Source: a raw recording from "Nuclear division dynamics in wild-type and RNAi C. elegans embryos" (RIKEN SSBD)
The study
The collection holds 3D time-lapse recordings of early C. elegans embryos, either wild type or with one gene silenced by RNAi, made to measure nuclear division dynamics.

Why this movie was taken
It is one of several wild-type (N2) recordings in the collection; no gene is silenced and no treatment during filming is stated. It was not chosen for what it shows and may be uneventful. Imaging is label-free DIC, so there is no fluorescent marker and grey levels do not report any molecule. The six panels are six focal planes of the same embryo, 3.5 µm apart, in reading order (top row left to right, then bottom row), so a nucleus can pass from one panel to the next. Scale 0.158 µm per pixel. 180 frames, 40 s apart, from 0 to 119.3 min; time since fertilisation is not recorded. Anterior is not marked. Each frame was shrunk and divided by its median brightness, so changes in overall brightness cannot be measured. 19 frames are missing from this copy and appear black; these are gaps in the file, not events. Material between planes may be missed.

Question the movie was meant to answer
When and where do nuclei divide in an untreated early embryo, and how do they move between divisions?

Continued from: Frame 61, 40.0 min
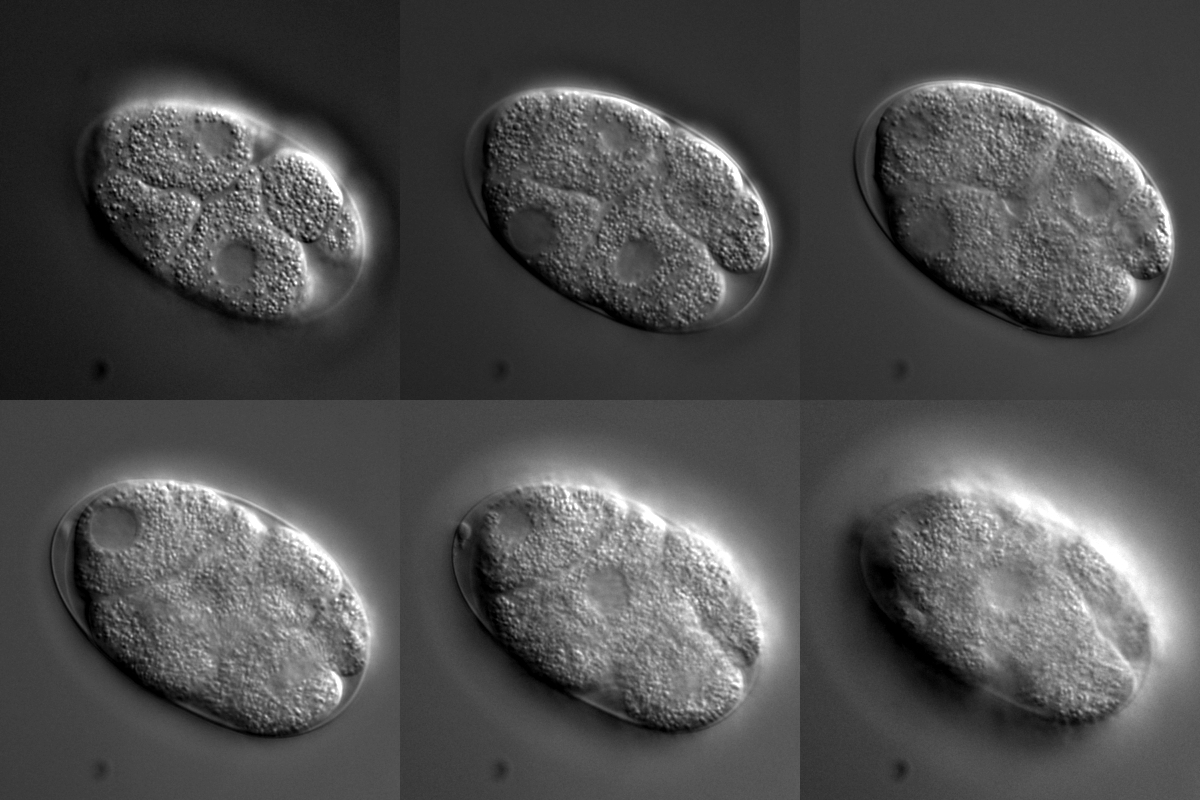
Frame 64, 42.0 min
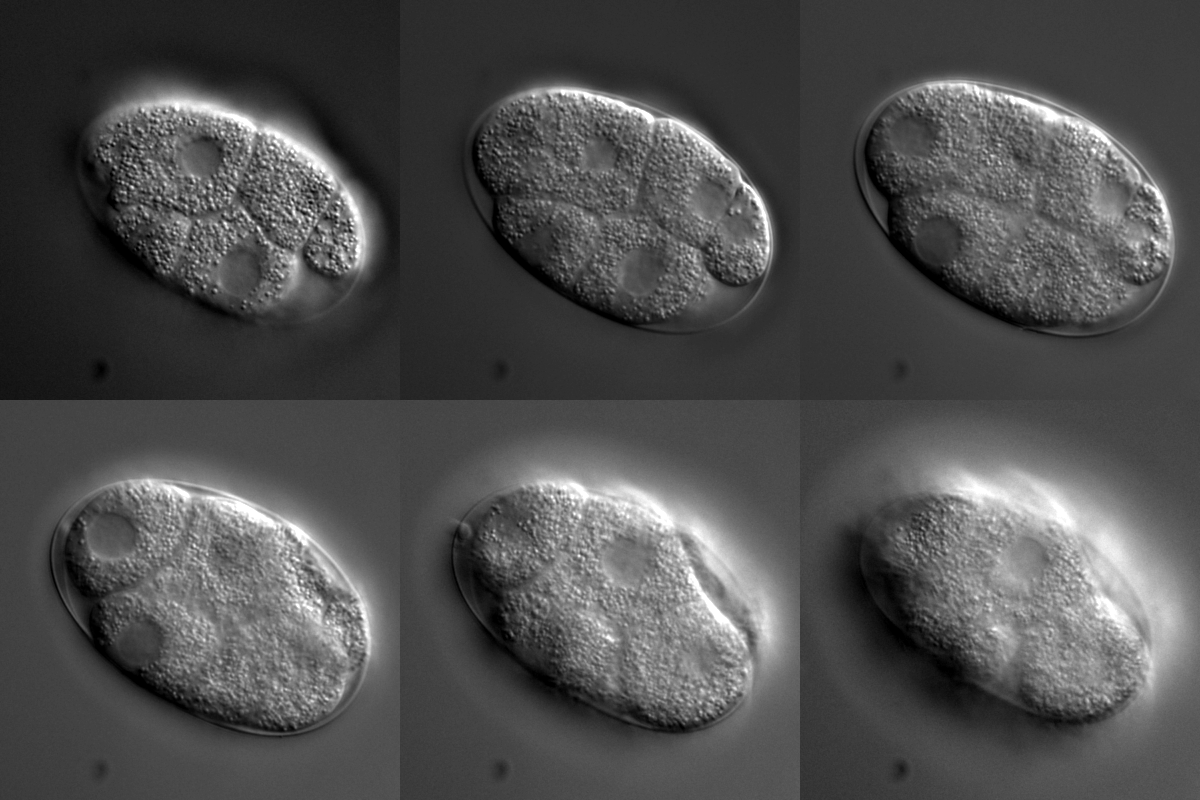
P2 has largely completed its division, and the embryo is settling into the eight-cell stage. The small P3 sits at the posterior tip in the first planes, separated from E by a straight boundary. E's nucleus is round and clear, while the zone in P3 where a nucleus is re-forming remains less distinct. C, the dorsal product, lies in the last planes behind the AB cells, with only a faint nuclear zone.

The cells are also rearranging through depth. E and P3 withdrew from the last planes, opening a ventral-posterior cleft there, while in the first plane E closed its cleft with MS and now meets it along a straight boundary. The last-plane cell, probably ABpl, meanwhile bulged ventrally, its nucleus shifting the same way, mostly before 41.3 min. The ventral MS-E-P3 row therefore moved toward the presumed right side. P2's division and shell confinement could have driven this, with ABpl filling the space; active cortical flow is another possibility. In other work, chiral contractility tilts the posterior midline rightward around this stage.

The AB cells now have sharper, more convex boundaries, with a notch at the anterior-dorsal margin. As before the previous AB divisions, this probably reflects rising premitotic cortical tension, although their nuclei remain intact.

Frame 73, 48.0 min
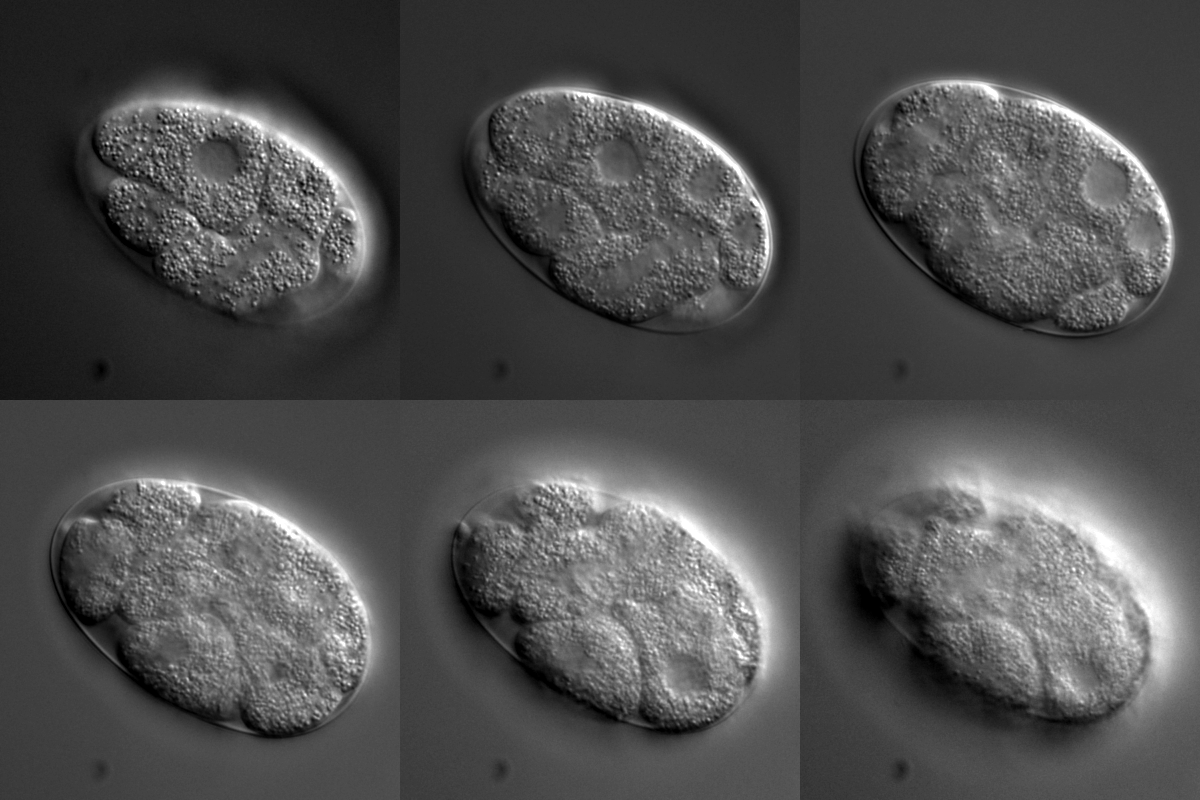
The four AB cells have entered their next mitosis together and are dividing, carrying the embryo from 8 toward 12 cells. Their nuclei lost definition between about 44.0 and 46.7 min, and granule-poor patches and streaks replaced them, consistent with envelope breakdown and spindle assembly. By 48.0 min deep clefts had split the anterior into new lobes. This fast reshaping probably reflects anaphase elongation and furrowing, but overlap in depth leaves completion uncertain.

The other four cells keep smooth, intact nuclei: MS with a large one in the first two planes, E just behind it, the small P3 at the posterior tip, and C in the last planes, where its nucleus became distinct after 44.0 min. The founder cells of the EMS and P2 branches are therefore all in interphase or prophase while AB divides.

In other work, MS and E divide after this AB round, with C and P3 later still, so lineage-specific clocks fit this split.

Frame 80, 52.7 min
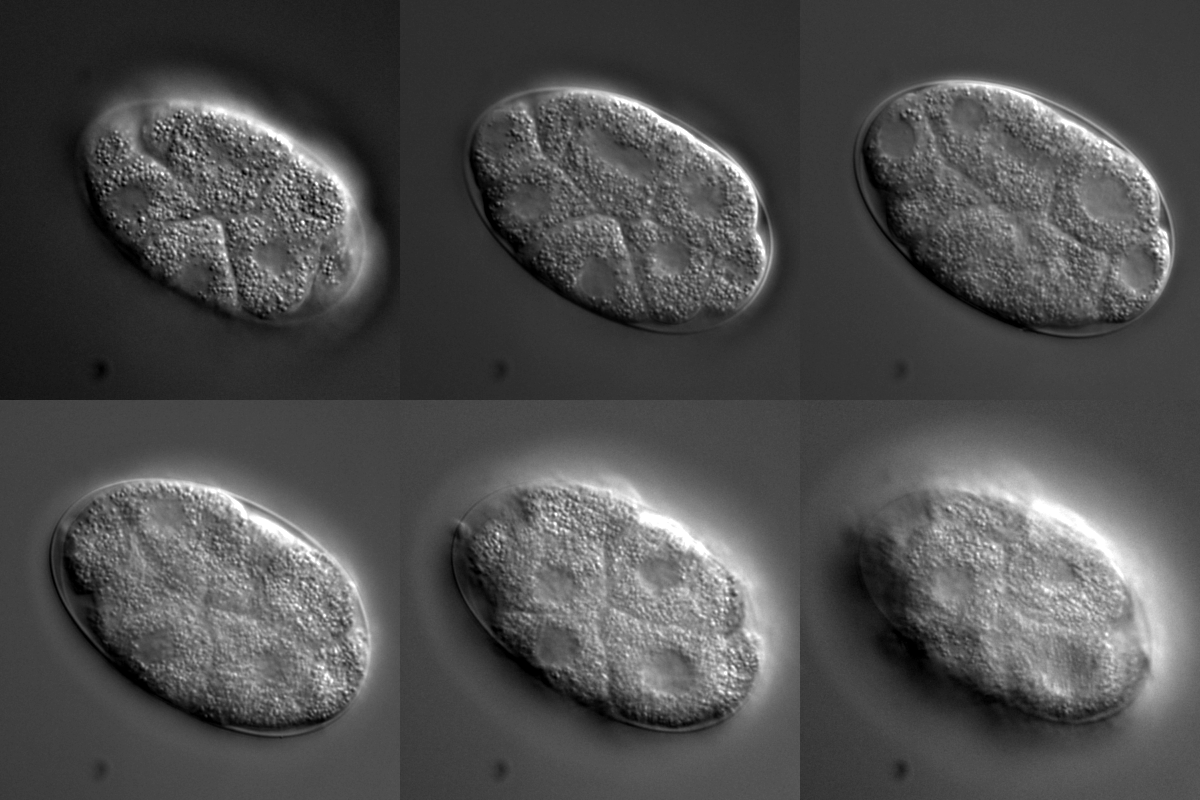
The embryo has finished the AB round and now holds about 12 cells, while the next lineage, MS, is entering mitosis. The AB daughters first rounded into separate lobes, including one that bulged sharply into the last plane by 48.7-49.3 min. By 51.3 min many had flattened together along straighter boundaries, probably as mitotic cortical tension fell and adhesive contacts spread. Clear, rounded nuclei reappeared in them and are distinct in both the first and last planes by 52.7 min, so AB nuclear division is complete.

The MS nucleus stayed smooth until about 50.7 min, then softened. By 52.7 min an elongated, blurred granule-poor zone had replaced it, consistent with envelope breakdown and early spindle assembly, although no furrow is visible. The E nucleus, just posterior, remains large and round, as do those of P3 and C. MS preceding E matches known wild-type timing and supports these identities; lineage-specific cell-cycle control probably sets this order.

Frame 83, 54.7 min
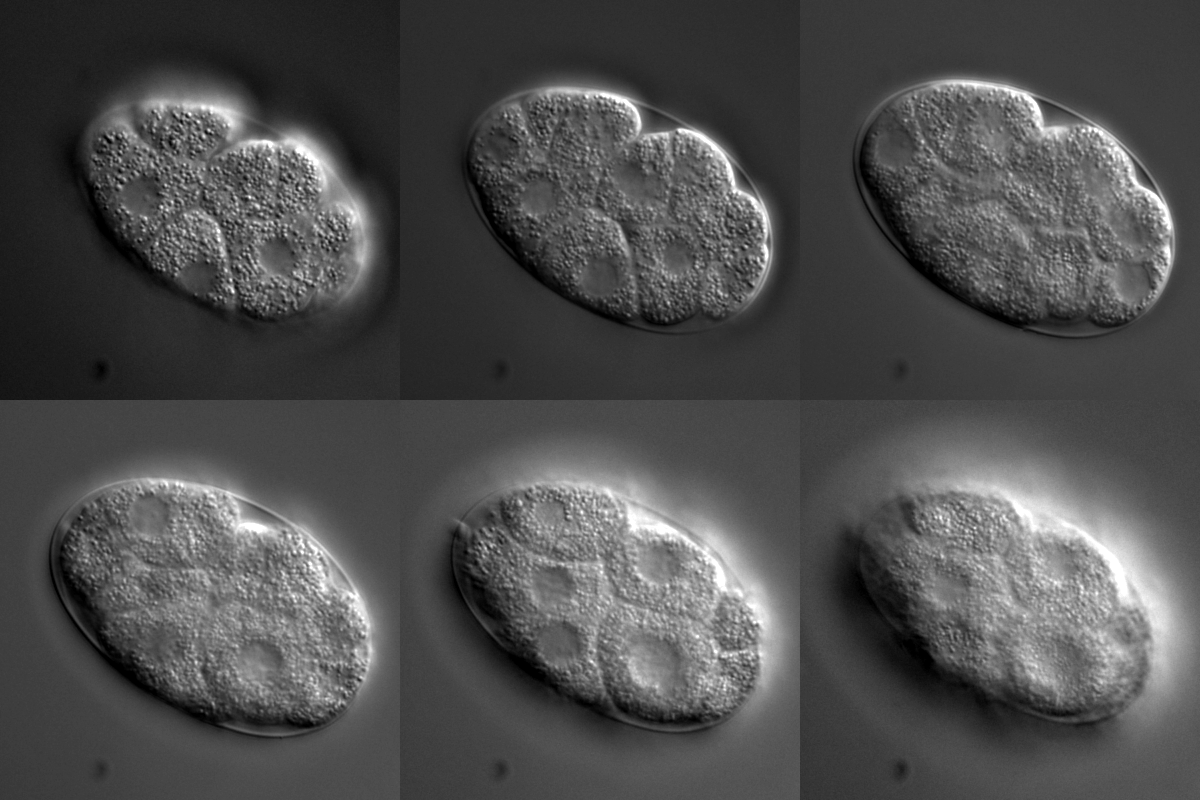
MS has gone through anaphase and is dividing into anterior MSa and posterior MSp, with E following about a minute behind. A shallow ventral notch appeared over MS's spindle region at 53.3 min and cut deeply through several planes by 54.0 min. Clear patches on either side at 54.7 min suggest re-forming nuclei, although completion in depth is uncertain. A separate boundary lies between MSp and E, so the new cleft is not simply the old MS-E border opening. Within this tight shell, the rapid ingression probably combines actomyosin ring contraction with rounding of both daughters.

E's nucleus, round at 52.7 min, became a long granule-poor spindle zone lying along the anterior-posterior axis by 53.3-54.0 min, consistent with envelope breakdown and spindle elongation. By 54.7 min a second ventral notch had cut in over this zone through several planes, so E too is cleaving, into anterior Ea and posterior Ep. P3's intact nucleus lies just behind, which shows that the notch is E's furrow and not its border with P3.

The AB daughters keep distinct nuclei, and C and P3 hold large, smooth ones, so these lineages remain in interphase or prophase, preserving the expected order.

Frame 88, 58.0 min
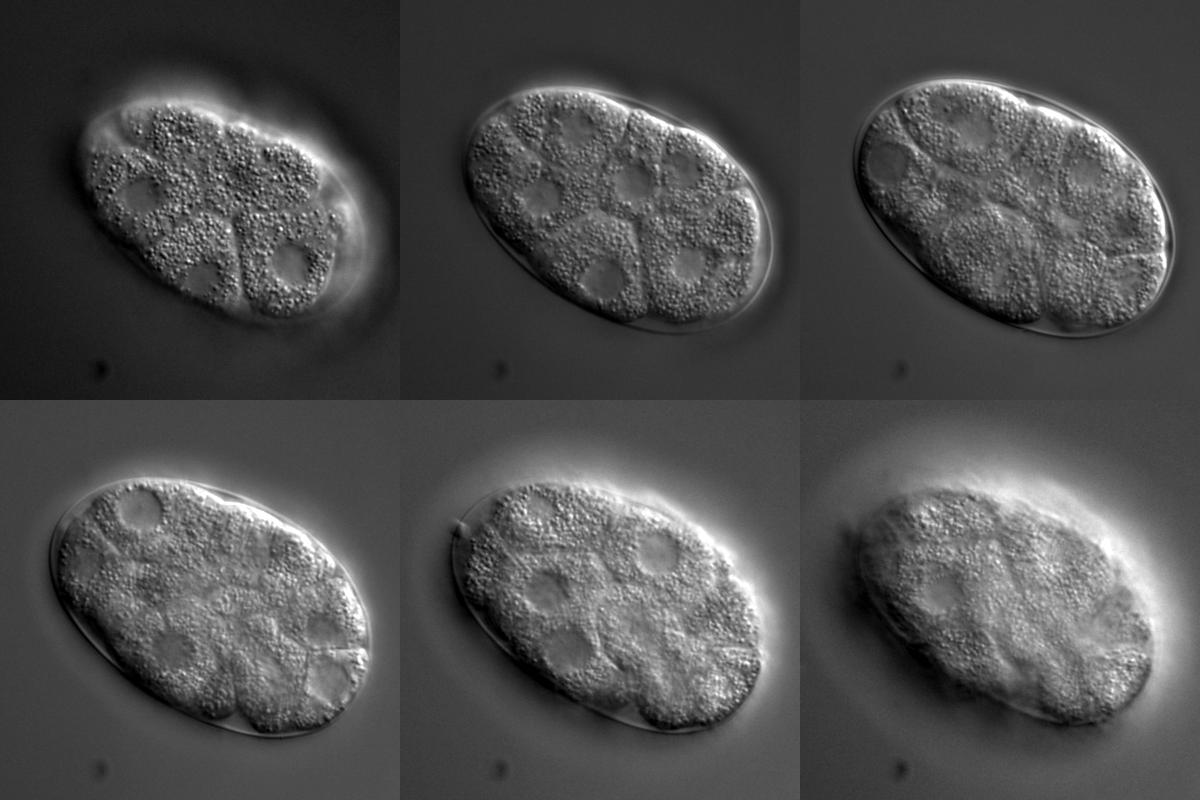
Mitosis has passed down the lineage from MS through E to C, and the AB cells and P3 have yet to follow. E's ventral furrow deepened at 55.3 min, and its smaller-looking posterior daughter, Ep, stood clear as a rounded lobe in front of P3 by 56.0 min.

C's nucleus, the largest in the later planes, blurred around 56.0-56.7 min and was gone by 57.3 min, consistent with envelope breakdown. A dorsal notch appeared and is deep at 58.0 min, consistent with C cleaving, but completion is not visible.

Meanwhile the ventral lobes flattened together, smoothing that margin, probably as cortical tension fell and adhesion spread after cytokinesis. Clear nuclei are back in MSa, MSp, Ea and Ep. P3, at the posterior tip behind a sharp boundary, and the AB cells keep intact nuclei, so the germline precursor still lags, fitting known wild-type order.

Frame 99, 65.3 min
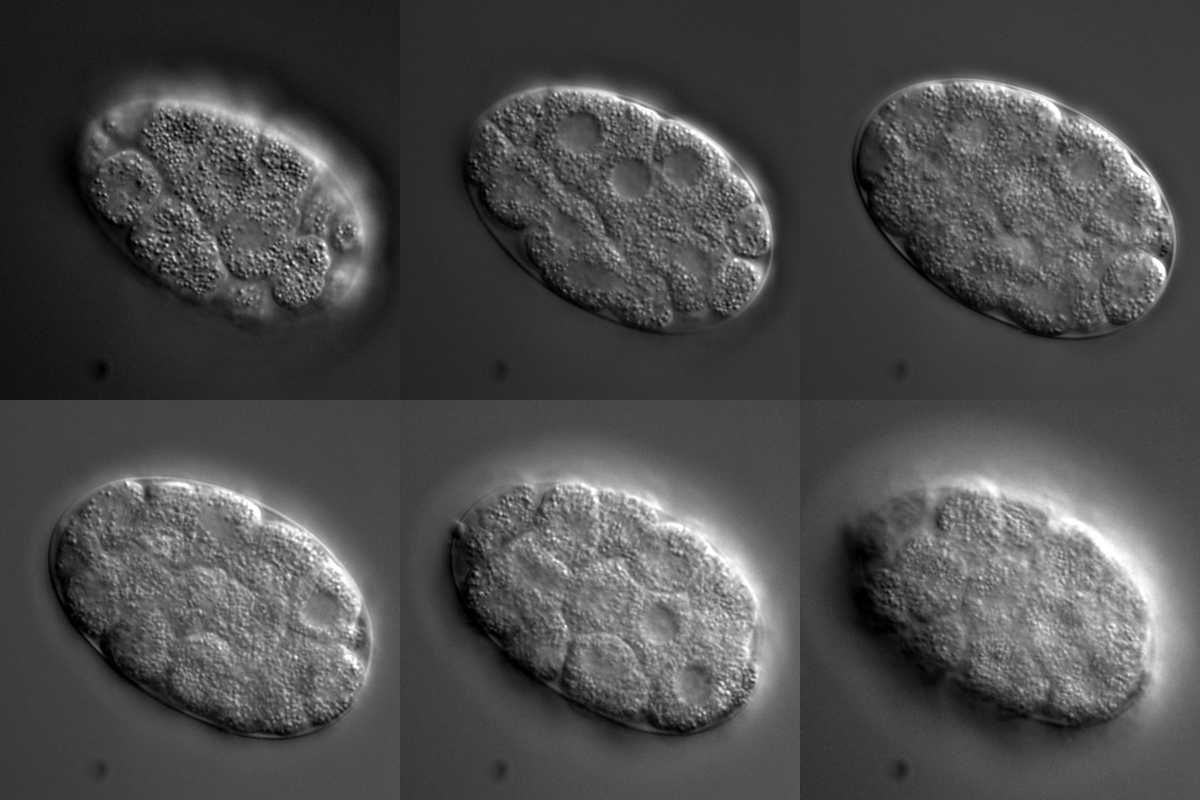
The AB lineage has entered its next round nearly in step and is dividing from 8 toward 16 cells, and P3 is dividing alongside it, while MS and E descendants stay in interphase or prophase. AB nuclei were still visible until about 61.3 min, although some in the later planes had begun to stretch and blur. Most had gone by 64.0 min, consistent with envelope breakdown, and by 65.3 min deep clefts had broken the anterior and dorsal surface into smaller rounded lobes. Probably anaphase elongation, ring contraction and mitotic cortical tension drive this together; overlap in depth leaves completion uncertain.

The nuclei of MS and E daughters remain round and intact among these dividing neighbours. Two posterior nuclei distinct in the fifth plane by 65.3 min are probably those of Ca and Cp, supporting completion of C's division.

P3, at the posterior tip, had a large nucleus until about 63 min and lost its outline by 64.0 min. At 64.7 min the cell was drawn out with a clear zone at each end, and by 65.3 min a cleft at the tip separated two rounded lobes. The smaller, ventral one beside Ep is probably P4 and the other D, which would keep the germline cell next to the gut precursors. In other work, P3 divides around this AB round.

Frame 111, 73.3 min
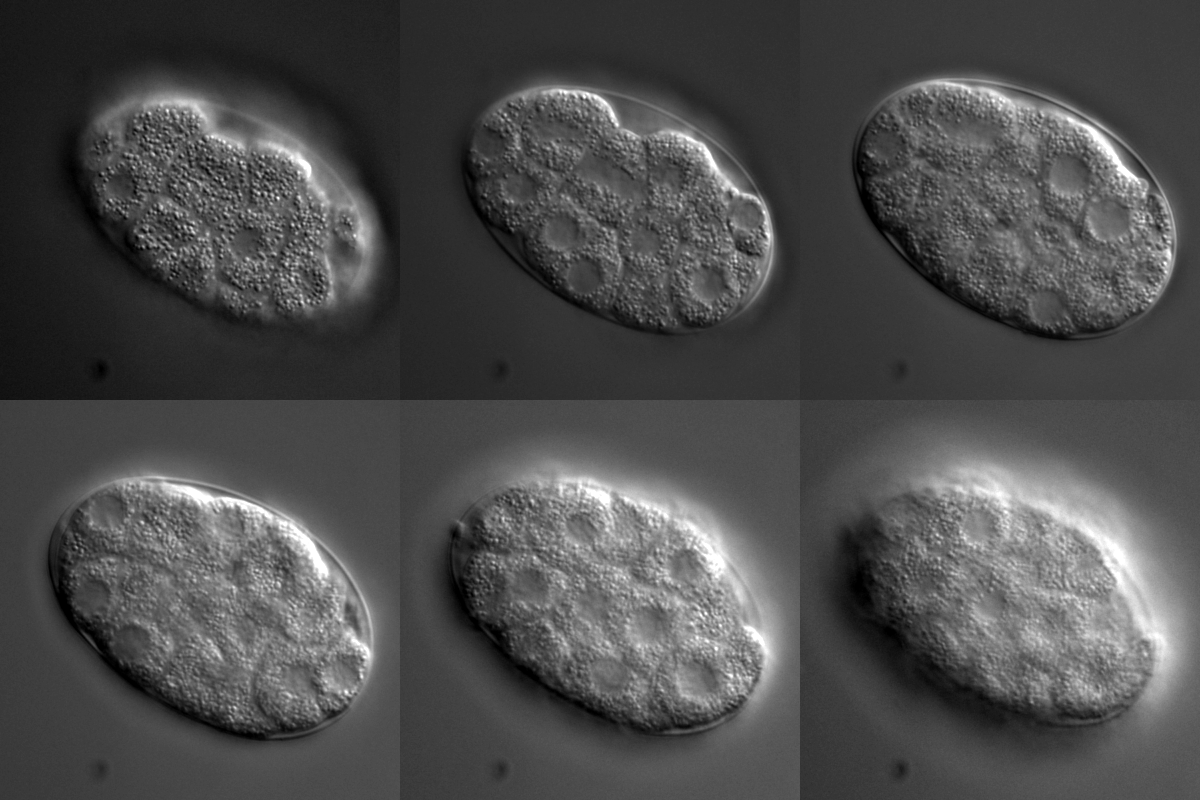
The AB lineage has finished its 8-to-16 round, and the MS daughters are now entering mitosis, so the embryo has probably reached about 24 cells. Rounded AB nuclei were visible by about 68.0 min and are distinct through the depth by 73.3 min, while lobed boundaries flattened as the cells probably lost mitotic tension and adhered again.

The two nuclei attributed to MSa and MSp were still rounded at 72.0 min but are now broad and blurred, consistent with approaching envelope breakdown; neither cell shows a furrow. The probable Ea and Ep nuclei remain large and round in the third plane, so E again trails MS.

From 70.6 min a notch opened on the presumed ventral surface, and the margin behind it drew away from the shell. MS rounding could cause this, or early gastrulation, in which Ea and Ep ingress through apical actomyosin contraction around the 26-cell stage; ingression is not yet visible.

Small posterior cells with nuclei support P3's division into D and P4, though their identities remain uncertain.

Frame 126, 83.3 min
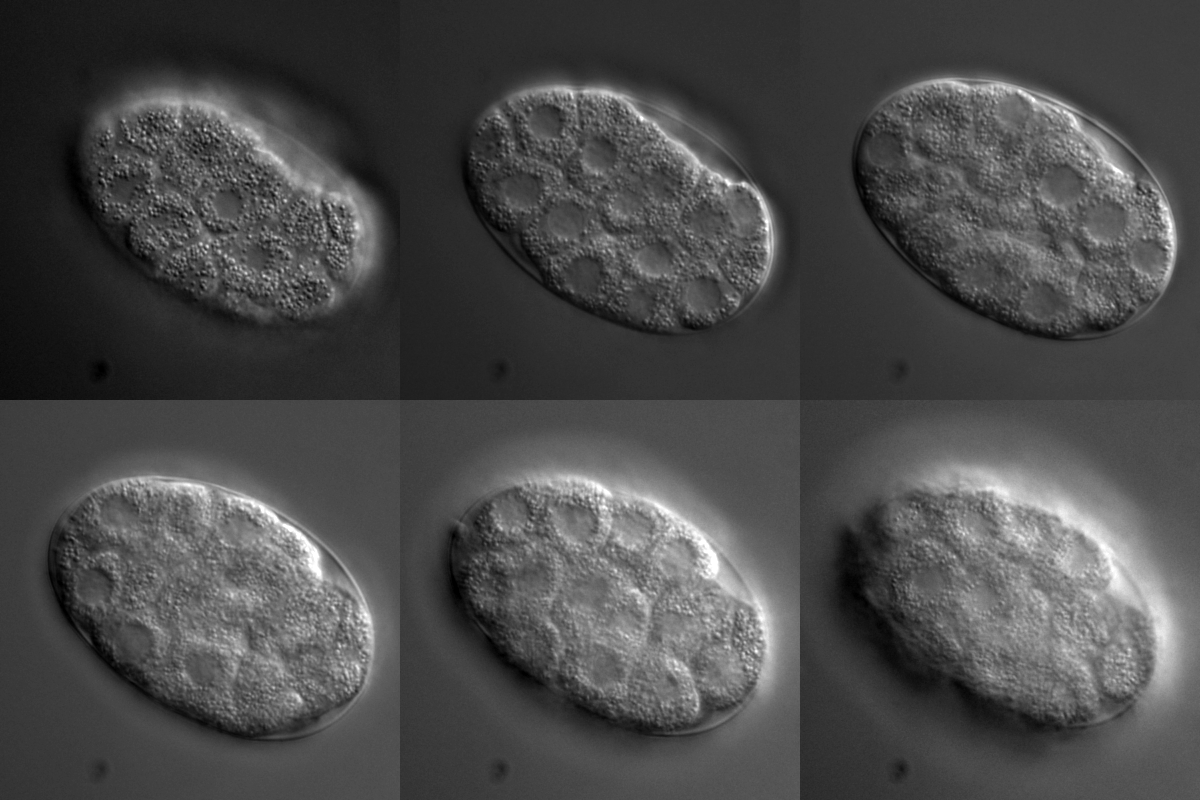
The MS and C lineages have finished a division, bringing the embryo to about 28 cells, and gastrulation is probably beginning on the ventral surface. Deep clefts separated rounded ventral lobes at 74.6-76.6 min, as expected from cleavage of MSa and MSp. By 78.6 min the lobes had flattened together, and clear nuclei were back near that surface by 80.0 min.

The two C nuclei in the fifth plane lost their outlines at about 80.0-81.3 min, one slightly before the other. By 82.7 min sharp new boundaries curved around rounded posterior dorsal cells, as expected if Ca and Cp both cleaved.

The posterior ventral margin became a smooth, shallow concavity between raised neighbours. Beneath it, the nucleus of Ea sank about 2.5 µm inward and that of Ep about 1 µm, while a dorsal nucleus in the same plane held its place. In other work, apical myosin contracts in Ea and Ep at this stage, about 18 min after their birth, and MS descendants extend over them (PMC3583717). The inward shift fits early ingression, although relaxation after the MS division could also shape this margin. AB nuclei remain distinct, so most have not begun their next mitosis.

